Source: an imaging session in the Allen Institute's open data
# Just under layer 4, running can quiet one visual cortex neuron in eight

For two and a half minutes a mouse sat almost still and watched small spots flash on a grey screen. Then it began to run, and the spots went on as before. At the top of layer 5 of its primary visual cortex, average activity hardly moved. Yet one set of large neurons had fallen almost silent, and another set, mixed in among them, had taken over. In layer 4, a few cell bodies higher, such switching was rare.

This recording happens to straddle the boundary between those two layers. It shows how much changes within less than a fifth of a millimetre: how cells answer to the animal's state, and how much they care which way things move.

## The circuit and the experiment

Layer 4 is the main entry point for visual signals from the thalamus. Layer 5 sends results onward. Its upper part holds mostly slender pyramidal cells that project to other cortical regions, and its lower part holds thick ones that project to subcortical targets (Harris and Shepherd, 2015). Running is known to strengthen visual responses on average (Niell and Stryker, 2010).

The animal was a five-month-old male whose excitatory neurons made the calcium indicator GCaMP6s. A two-photon microscope imaged six planes, 338 to 418 µm deep and taken to be 400 µm across, six times a second for an hour. Many neurons showed up in several planes, and the 2,004 outlines amount to about 1,081 distinct cells. Activity is given here as percent fluorescence above a cell's own baseline.

The mouse had no task. It saw drifting gratings, either full-screen or in a small patch, as well as flashing light and dark spots, photographs, a two-minute film and five minutes of plain grey. It ran 41% of the time, in long bouts at a median 45 cm/s. All measurements below come from this one session. Other work is cited, and guesses are marked.

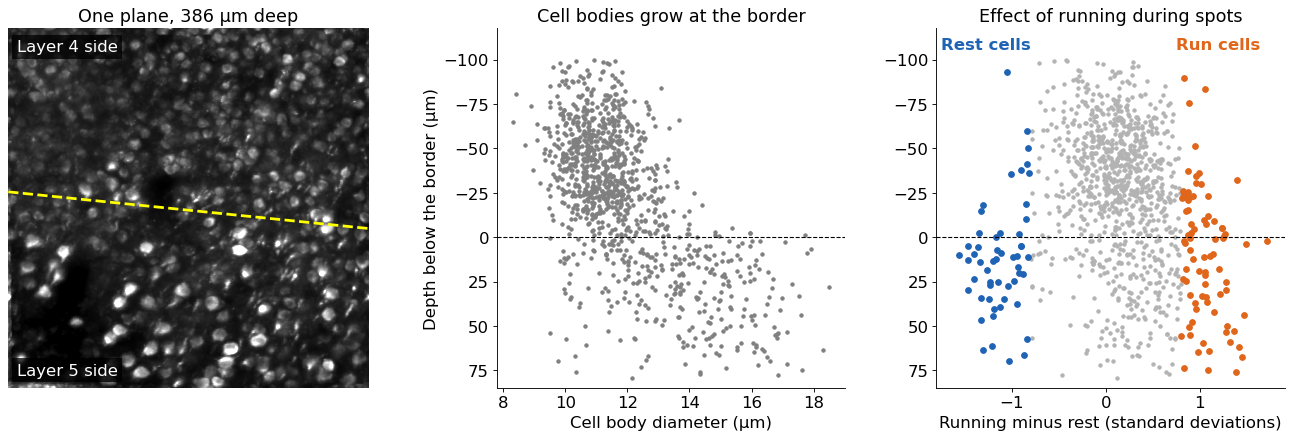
The layers lay at a slant to the imaging planes, so a single plane passes from small, crowded cell bodies about 11 µm wide to sparser ones about 14 µm wide. I take that change as the border between layers 4 and 5. It rests on anatomy alone and puts 777 cells in layer 4 and 304 in layer 5, from 100 µm above the border to 80 µm below. The right-hand panel shows what happens to the effect of running at the same line.

## 1. Two groups of cells trade places

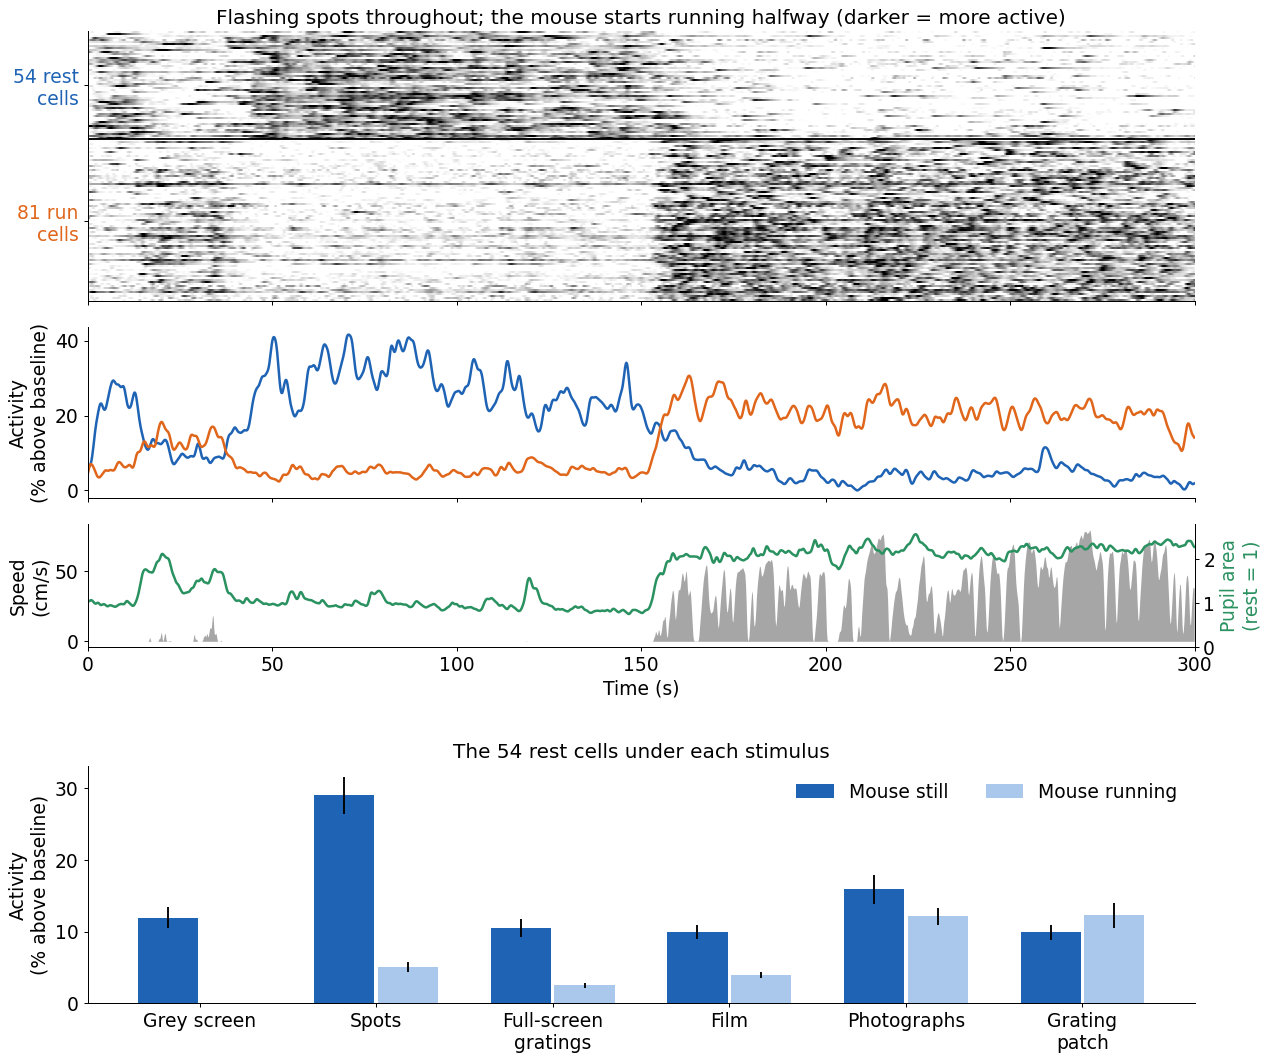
When the mouse started running during the spots, 54 cells dropped sharply, from 27% above baseline to 5%. I will call them rest cells. Another 81, the run cells, rose from 6% to 21%. Each of these cells shifted by at least 0.8 standard deviations of its own activity. Layer 5 as a whole went from 8.0% to 8.2%, so its average conceals the exchange. Layer 4 rose modestly, from 3.9% to 5.4%.

Rest cells made up 13% of layer 5 and 2% of layer 4. Among the third of cells with the clearest signals, the figures were 23% and 4%. Nearly three quarters of rest cells lay between 20 µm above the border and 40 µm below it, a slab holding only a third of all cells. Even there they were a scattered minority. They still made up about 8% of the cells further down, so their lower limit is unknown. Run cells also favoured layer 5, at 15% against 4%.

The two groups are not mirror images. Run cells are the upper end of a broad tendency to become more active with running. Rest cells form a separate cluster, with few layer 5 cells between them and the majority. The rest cells in layer 5 produced 42% of its inferred firing during spots when the mouse was still, and 8% when it ran.

The groups were picked from this one episode, which exaggerates the contrast, but the rest cells' silence recurred. During the film, running lowered them from 10% to 4%. During full-screen gratings it lowered them from about 10% to 2.5%. In each case 50 of the 54 cells went down. It did not recur everywhere. During photographs and during the grating patch, only 28 of the 54 went down, no better than chance, although their average slipped from 16% to 12% during photographs.

The run cells' surge belonged mainly to the spots. Most of them rose with running under the other stimuli too, but only from about 5% to 8% during the film, and the group averaged under 10% in every case.

Movement of the brain does not explain the silence. A cell sliding out of one plane should brighten in the next, but rest cells dimmed in about nine of ten views from both above and below. The tissue around them grew 3% brighter while their own raw fluorescence fell 14%. They were just as quiet when the running mouse held its eye in the resting position.

My guess is that running brings an inhibitory or modulatory input that strong excitation can overcome. The exceptions fit this only loosely. Photographs and the patch drove the local tissue hardest during running, but the spots came close, and there the fall was steepest.

## 2. The switch follows arousal and is slow to reset

Sustained running was not required. Early in the episode shown above, the pupil widened for about 25 seconds while the mouse took only a few steps, and the two groups briefly changed places. Across 53 pupil dilations without running, rest cells dipped in 37 and run cells rose in 36. These shifts were small, with rest cells going from 13.6% to 11.3%, and the remaining layer 4 cells barely changed. Full running, which more than doubled the pupil's area, had a far larger effect.

Rest cells declined at all six starts of a long run that followed a quiet spell. They came back slowly. Averaged over seven stops, none of them during spots, they stood at 6% just before the stop, 8% five to ten seconds later and 16% after fifteen to twenty seconds. The indicator lights up within a fraction of a second, so it cannot cause this delay. The pupil was slow to reset too, and was still enlarged at the end of that time.

Such timing suggests a lingering neuromodulator more than a signal from the legs. Acetylcholine is a candidate. In slices of prefrontal cortex it favours layer 5 cells that project to the thalamus and brainstem over neighbours that project within the cortex and striatum (Gulledge, 2024). Arousal also alters the output of the retina itself (Schröder et al., 2020), and a wider pupil admits more light, so some of the switch could be inherited from the eye.

Whether the two groups inhibit each other is open. On the grey screen their fluctuations were nearly unrelated, but run cells were almost silent there. During an earlier period of spots the two group averages moved in opposition, with a correlation of about −0.45, which a shared arousal signal could also produce.

## 3. Flashing spots drive rest cells hardest

Rest cells need more than stillness to reach full activity. In that earlier period of spots, they averaged 30% above baseline, against 12% on the grey screen that followed. The mouse was still throughout both, and 48 of the 54 cells preferred the spots. Their activity climbed within about two seconds of the first spots and then sagged from 41% to 23% over four minutes. That fading is real, but it stops well short of the 5% reached in running.

All this activity did not make their spot responses easy to locate. About 20% of rest cells had a receptive field, meaning a place on the screen where a spot reliably excited them. That is close to the quarter found among all cells, though below the 45% or so among other clear layer 5 cells. Among run cells 54% had one, largely because running boosted their responses. With the mouse still, rest cells had receptive fields about as often as the average cell, and the run cells' lead shrank to about ten percentage points.

Rest cells differed in two further ways. Their calcium transients took a median 1.7 seconds to fall by half, against 1.15 seconds in run cells and in layer 4, among cells with clear signals. This could mean longer bursts, slower calcium clearance or simply more indicator. Their fluorescence also fluctuated together on the grey screen, with pairwise correlations of 0.06, against 0.02 for other clear layer 5 cells.

My guess is that they are one type of layer 5 pyramidal cell, which pools weak input over a wide area and is kept active by mutual connections or a shared slow input. Electrode recordings have picked out a physiological group at the very top of layer 5, possibly transitional with layer 4 (Senzai et al., 2019). Nothing here shows that these are the same cells.

## 4. Preference for direction fades with depth

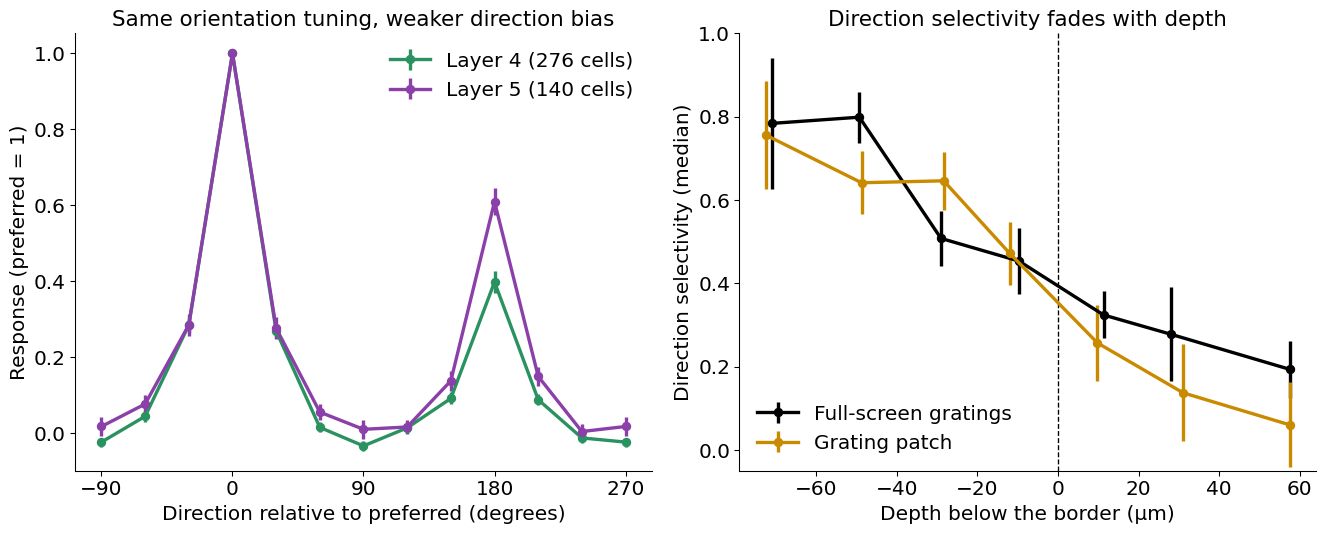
Full-screen gratings evoked selective responses in 45% of cells, and the patch did so in 35%. Tuned cells in both layers were sharply selective for the orientation of the stripes. A 30 degree turn cut their response to full-screen gratings to under a third, and a right angle abolished it.

The layers differed over which way the stripes moved. On a scale where 0 means equal responses to opposite directions and 1 means a response to only one, the median layer 4 cell scored 0.58 and the median layer 5 cell 0.28. Among tuned layer 4 cells, 57% responded at least three times more to one direction than to its opposite, against 29% in layer 5. These values come from trials other than those that established each cell's preference. The patch gave the same result, 0.63 against 0.18, although the mouse mostly sat during the patch and mostly ran during the full screen.

The decline was gradual, from about 0.8 in the highest cells to 0.2 or less in the deepest, with no step at the border. Poorer images at depth are an unlikely cause. Preferred responses were the same size in both layers, the clearest cells showed the same gap, and blurring neighbours together would have spoiled orientation tuning too. For full-screen gratings, though not clearly for the patch, the decline also appeared within planes, following the slant of the layers.

Layer 4 cells can build direction selectivity from converging thalamic inputs (Lien and Scanziani, 2018), and they may inherit some from direction-selective thalamic axons that end in the middle layers (Zhuang et al., 2021). A plausible reading is that deeper cells get less of this direct input and instead add up cortical cells that share an orientation but prefer opposite directions. That would keep the axis of motion and lose its sign. Any extra step is quick: calcium responses to a spot reached half height at about 175 ms in layer 4 and 190 ms in layer 5, a gap near the limit of this recording.

## 5. Running favoured the small grating

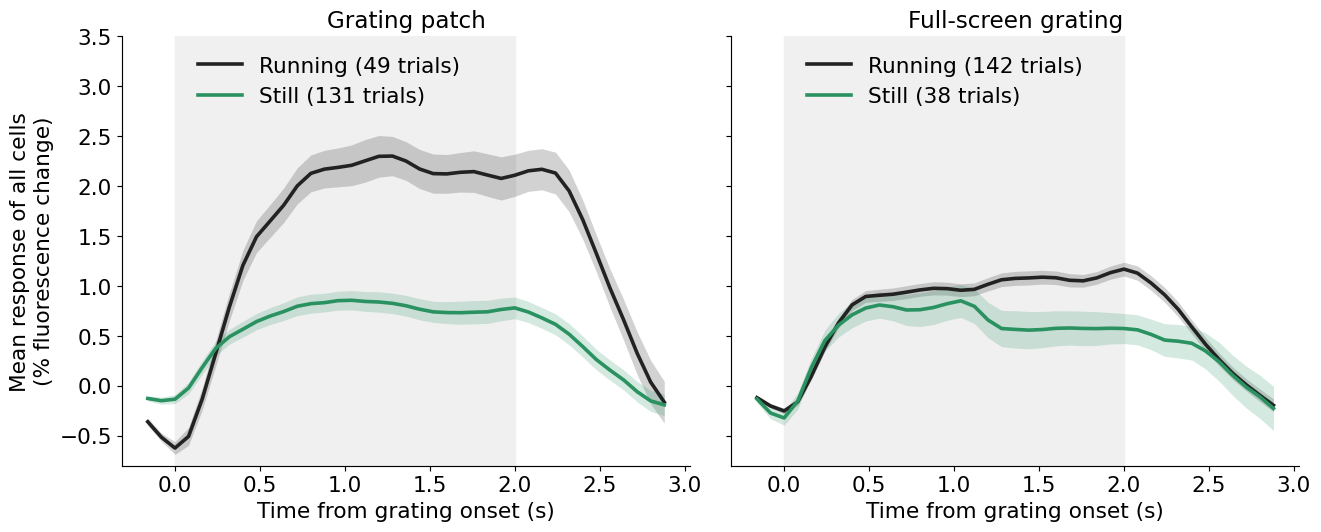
While the mouse sat, the patch and the full screen raised the population about equally, by 0.8% and 0.7%. These figures are small because they average over all cells and all directions. During running, the patch response grew 2.7-fold, to 2.15%, whereas the full-screen response grew 1.5-fold, to 1.0%. The patch therefore became twice as effective as a stimulus that contained it. This held in both layers and at matched running speeds.

A weaker response to a larger stimulus is called surround suppression, and running has been reported to reduce it (Ayaz et al., 2013). Here the population average went the other way. Two things limit that conclusion. First, tuned cells roughly doubled their response to their own best grating at both sizes, so the extra patch response seems to come from weaker, non-preferred responses. Second, all running with the patch fell in one bout, when the patch was first shown, so novelty may contribute. The response did fall to its usual resting size once that bout ended, and the second series of patches, begun at rest half an hour later, opened with no such surge (0.9%).

In the upper layers, somatostatin interneurons supply surround suppression (Adesnik et al., 2012), and they become more active when a mouse runs during visual stimulation (Pakan et al., 2016). If they do the same here, running could add excitation broadly while large stimuli recruit enough inhibition to cancel all but each cell's best response. This is a guess, as no inhibitory cells were recorded.

## 6. Neighbours share a view and little else

A quarter of the cells had receptive fields, and these shifted in an orderly way by about 25 degrees of visual angle across the imaged tissue. Other properties were scattered. Cells 30 to 100 µm apart differed in preferred orientation by 44 degrees on average, and cells over 200 µm apart by 45 degrees, the value expected by chance.

The film responses of nearby cells correlated at 0.008 and those of distant cells at 0.005. That difference exceeds chance but is tiny beside the 0.29 that a cell reached with itself across separate showings. On the grey screen, near and far pairs correlated at 0.019 and 0.017, and pairs across the border were as alike as pairs within layer 4. Only cells within 15 µm of each other sideways were clearly more similar, which overlapping light can explain.

Sideways position thus sets where a cell looks, while its particular inputs probably set what it responds to. The rest cells fit this picture: their depth and their behaviour marked them out, but they did not clump within layer 5.

## 7. Few cells ignored the screen, and some were odd

Two hundred cells, just under a fifth, showed no brisk, selective response to any stimulus. They made up 22% of layer 4 and 9% of layer 5. Many such cells still followed the film with slow, repeatable swings in fluorescence, and counting those swings leaves only 5 to 10% of all cells unresponsive.

Faint signals account for much of the apparent indifference. The share without a brisk response was 40% in the noisiest quarter of cells and only 5% in the clearest. The same caution applies to an apparent advantage of layer 5 in following the film, which vanished among the clearest cells. Of the 13 clear cells without a brisk, selective response, six were rest cells. A neuron that looks useless in a visual test may be reporting the animal's state.

Another 36 cells, 29 of them in layer 4, were clearly more active on plain grey than during any kind of stimulus. They averaged 14% on grey and 5% during spots, with the mouse still in both. Cells chosen from the first half of the grey period kept a weaker form of this preference in the second. They may be released from inhibition when contrast disappears.

Three individual cells stood out. One, at the border, was an extreme rest cell: it averaged 15% when the mouse was still and 2% when it ran, and it showed little visual selectivity. A second, in layer 5, dimmed during full-screen gratings in 11 of 12 directions, yet in all eight showings of the film it peaked at the same moment, 112 to 114 seconds in.

The third, also in layer 5, was among the most reliable followers of the film. It was equally active during the film whether the mouse sat or ran, at 25% and 26%. During full-screen gratings it averaged under 10% at rest and 37% in running. Even within one neuron, running had no fixed gain. Its effect perhaps depended on which inputs the stimulus had engaged.

## What this adds up to

In this mouse, layer 4 carried a strongly directional account of the screen, and running mostly turned it up. A few tens of micrometres lower, cells kept orientation and gave up much of direction, and a distinct minority went quiet when the mouse ran during spots, the film or full-screen gratings. Under those stimuli, whatever listens to upper layer 5 would hear from partly different neurons in a quiet animal and an aroused one, even when the total activity is the same. Whether those neurons send their axons to different places is the main question this session leaves open.

